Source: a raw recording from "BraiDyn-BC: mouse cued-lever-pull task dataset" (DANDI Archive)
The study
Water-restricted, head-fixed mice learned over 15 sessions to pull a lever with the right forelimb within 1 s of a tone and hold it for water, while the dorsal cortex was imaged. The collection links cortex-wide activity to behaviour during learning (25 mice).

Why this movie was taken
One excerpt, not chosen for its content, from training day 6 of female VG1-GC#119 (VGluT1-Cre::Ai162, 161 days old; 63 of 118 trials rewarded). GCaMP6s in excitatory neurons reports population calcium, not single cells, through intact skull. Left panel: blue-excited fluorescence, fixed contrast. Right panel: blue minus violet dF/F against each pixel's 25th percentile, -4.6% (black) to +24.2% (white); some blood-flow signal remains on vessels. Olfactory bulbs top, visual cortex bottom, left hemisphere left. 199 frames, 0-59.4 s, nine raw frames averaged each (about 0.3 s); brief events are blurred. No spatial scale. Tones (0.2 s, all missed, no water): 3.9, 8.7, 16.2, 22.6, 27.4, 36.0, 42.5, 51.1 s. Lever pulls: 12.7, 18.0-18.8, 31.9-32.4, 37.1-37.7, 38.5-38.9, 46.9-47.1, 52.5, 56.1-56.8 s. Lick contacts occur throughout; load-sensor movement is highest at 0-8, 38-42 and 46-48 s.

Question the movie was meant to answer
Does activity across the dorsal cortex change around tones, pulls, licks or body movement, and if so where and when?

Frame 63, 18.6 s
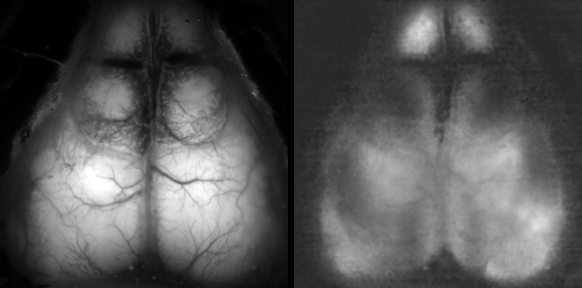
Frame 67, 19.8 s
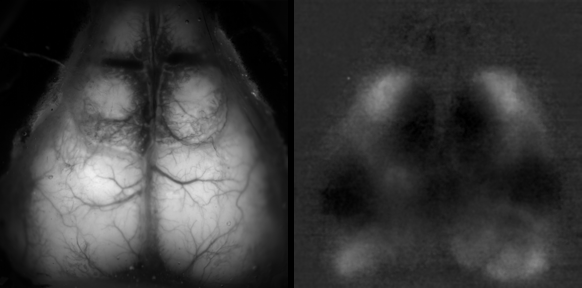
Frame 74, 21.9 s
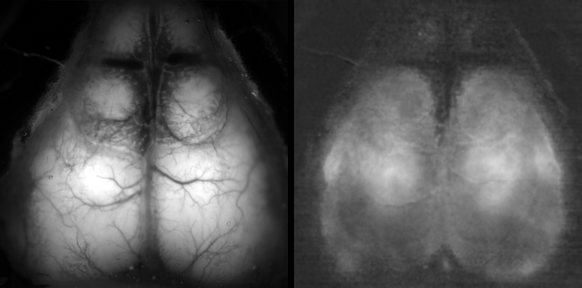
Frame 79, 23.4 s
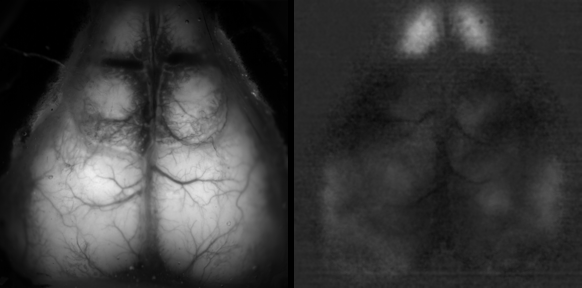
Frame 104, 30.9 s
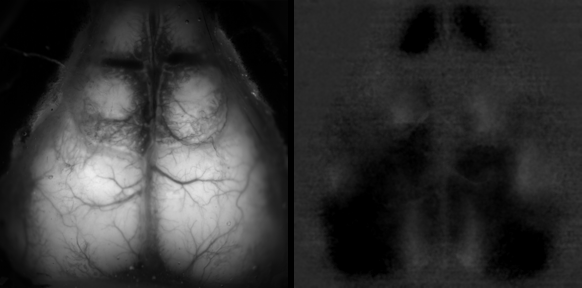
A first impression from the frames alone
Isolated bilateral frontolateral activation that sometimes leads to action and sometimes stops. Seen: frontolateral cortex switches on symmetrically while much of medial and posterior cortex is low at 17.7, 19.8, 25.5, 50.4 and more weakly 59.1 s, with no lick contact at that moment. It precedes a pull (17.7), licks (25.5, 50.4) or no immediate event (19.8); the outcome at 59.1 is cut off. At 19.8 s it is sharply set against low medial frontal and lateral somatosensory territory. Inference: this could be a preparatory state that either releases or withholds movement, with 19.8 s a possible aborted attempt. Small face or tongue movements that miss the spout are the main alternative.

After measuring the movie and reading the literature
Two-sided frontal flashes, most not leading anywhere
A patch at the outer front edge of both sides of a mouse's cortex briefly lights up alone, sometimes just before a lick or lever pull, but 20 of 24 such flashes counted across six one-minute clips were not followed by either within a second (16 of them in one resting mouse), and whether small face movements or a readiness to act cause them could not be tested.

Not tested first: no face video, so neither covert mouth movement nor motor preparation can be seen. What follows separates counts from inference.

Seen. Frontolateral cortex on both sides lights up by itself at 17.7, 19.8, 25.5 and, more weakly, 59.1 s, rising to about 4-9% while medial frontal cortex is below baseline. It is present in the blue-only image and is not motion. The four anterior maps are nearly identical (r 0.89-0.97). The fifth cited event, 50.4 s, is a broader, different pattern (r 0.30-0.49). Averaging to 0.3 s cannot make a symmetric patch but blurs onset order, and the clip's end hides the outcome at 59.1 s.

The reader's interpretation, a state that releases or withholds movement, is not supported, though not refuted. The one candidate aborted attempt, 19.8 s, is as large as the events before a pull and a lick (8.9 against 9.0 and 9.7%) and follows a pull that ended 1 s earlier with visual cortex still active, so an aftermath is an equal reading. Only 2 of 12 licks and 2 of 8 pulls had an isolated frontolateral frame in the second before.

Across six clips a template rule finds 25 events; 24 have known outcomes and 20 were not followed by a lick or pull within 1 s. Sixteen of those come from one resting, lick-trained mouse, with longer events and only one action, so they show that the pattern is not sufficient for action, no more. The pattern repeats convincingly in 3 of 5 other movies; in two other task mice it is doubtful.

Evidence against me: in task movies 4 of 8 events were followed within 1 s, where 2.33 were expected (p 0.17), and 4 of 6 in the same mouse (p 0.09). Every setting tried leaned this way, one at nominal p 0.02-0.04. Frontolateral activity also leads limb cortex by about one frame in two movies, and the load sensor is quiet around three events. A moderate link to upcoming action is therefore possible.

I favour a recurring orofacial/anterolateral motor pattern, sometimes the leading edge of a lick (about 55%; area name and movement inferred). The nearest opened paper shows focal frontolateral activity before licking, including without jaw movement; ALM firing leads lick contact by 0.2-0.3 s, self-initiated pulls are predictable and resting motifs recur. The parts of the source paper read do not report it. The dataset's 100 Hz face video would decide.

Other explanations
1. Preparatory state that releases or withholds action (the reader's reading). Needs: video without movement at unfollowed events, outcome predicted by event features, and silencing; none could be run. For: 17.7 and 25.5 s lead by 0.3-0.4 s from a quiet cortex; consistent but non-significant excess in task movies. Against: one possible withheld case here, equal size across outcomes, 16 unfollowed events at rest. About 12%.
2. Early phase of lick/pull recruitment, no withholding. For: FL leads limb cortex by >=0.3 s at 3 of 11 onsets in the main movie and 5 of 13 in rec_16131138; the lagged correlations above. Against: 0 of 16 and 2 of 16 in the same mouse's later sessions (some onsets unmeasurable); median leads are below one frame; does not explain 19.8 s or the resting events. About 20% as the full account; compatible with the best explanation for 17.7 and 25.5 s.
3. For 19.8 and 59.1 s only: aftermath of a bout rather than an aborted attempt. For: both follow a pull by 1.0-2.3 s with residual visual activity; their whole-cortex maps correlate 0.80, against 0.47 and 0.66 with frame 86. Against: frame 198 also correlates 0.68 with frame 60, and their anterior maps are as close to 60 and 86 (0.89-0.97), so the anterior pattern is not a distinct class. n = 2.
4. Haemodynamic, motion or display artefact: blue-only signal, symmetric, shifts <=0.05 px. The violet channel was not available separately. About 2%.
5. Tone response: events at 1.5, 3.6 and 2.9 s after the last tone; none at rest. About 1%; possible for 51.3 s.
Remaining about 10%: other spontaneous state fluctuation without movement or preparation.

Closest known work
PMC8285666 (passages opened), nearest: in a cued delayed-lick task, wide-field activity in tongue/jaw motor cortex and ALM precedes licking and becomes localized to ALM in trials without jaw movement. Same: focal frontolateral signal before licking; movement and preparation explicitly separated. Differs: cued and trial-averaged. Left as new here: only single uncued events, most without a recorded action; no new mechanism. Note that its quiet-trial result shows preparation without jaw movement is possible, which counts for rival 1.
PMC9671502 (passages opened): self-initiated pulls and spontaneous movements decoded seconds ahead from wide-field activity. Differs: decoding; no isolated frontolateral event in passages read.
PMC10255067 (passages opened): ALM neurons in spontaneous licking; information rises 0.2-0.33 s before lick contact, mouth movement about 62 ms before. Similar lead; single units.
PMC12871110 (passages opened): 17 recurring resting motifs, some bilateral; a motor motif correlated with movement 0.6 s later. No frontolateral-only motif named in the text read.
PMC13746218 (only a short record available): phase of a resting rotational mode predicts whether a cued lever pull follows. Close to 'state decides action'; whether it used this dataset is not known.
PMC6859494 (abstract only): tongue-jaw motor cortex and licking.

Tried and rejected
Could not be run: face/tongue video, longer session, violet channel, silencing.
Artefact checks: duplicates, saturation, drift, blue-only signal; none explains the events.
Isolation rule (FL>3%, excess>3) set on the main movie and mapped by cortical outline: 7 events there, 4 followed within 1 s against a null of 0.31 (p 0.19); other task movies p 0.75, 0.52, 1.0, 0.21; 19 events at rest. It also caught broader patterns (frames 6-7 of rec_16131038; frames 9-10 of rec_16130751), so a stricter template rule (anterior r>0.75) replaced it.
Added on rechecking: circular-shift tests pooled over movies, two templates, three thresholds, three windows. All 18 settings have observed above expected in task movies; pooled p 0.04-0.38. My earlier wording that events are followed only at chance is withdrawn: 6-12 events cannot separate chance from a moderate link.
Template matches in other mice rely on approximate registration and may be under-counted. My earlier count of 5 of 5 repeating movies is narrowed to 3 of 5.

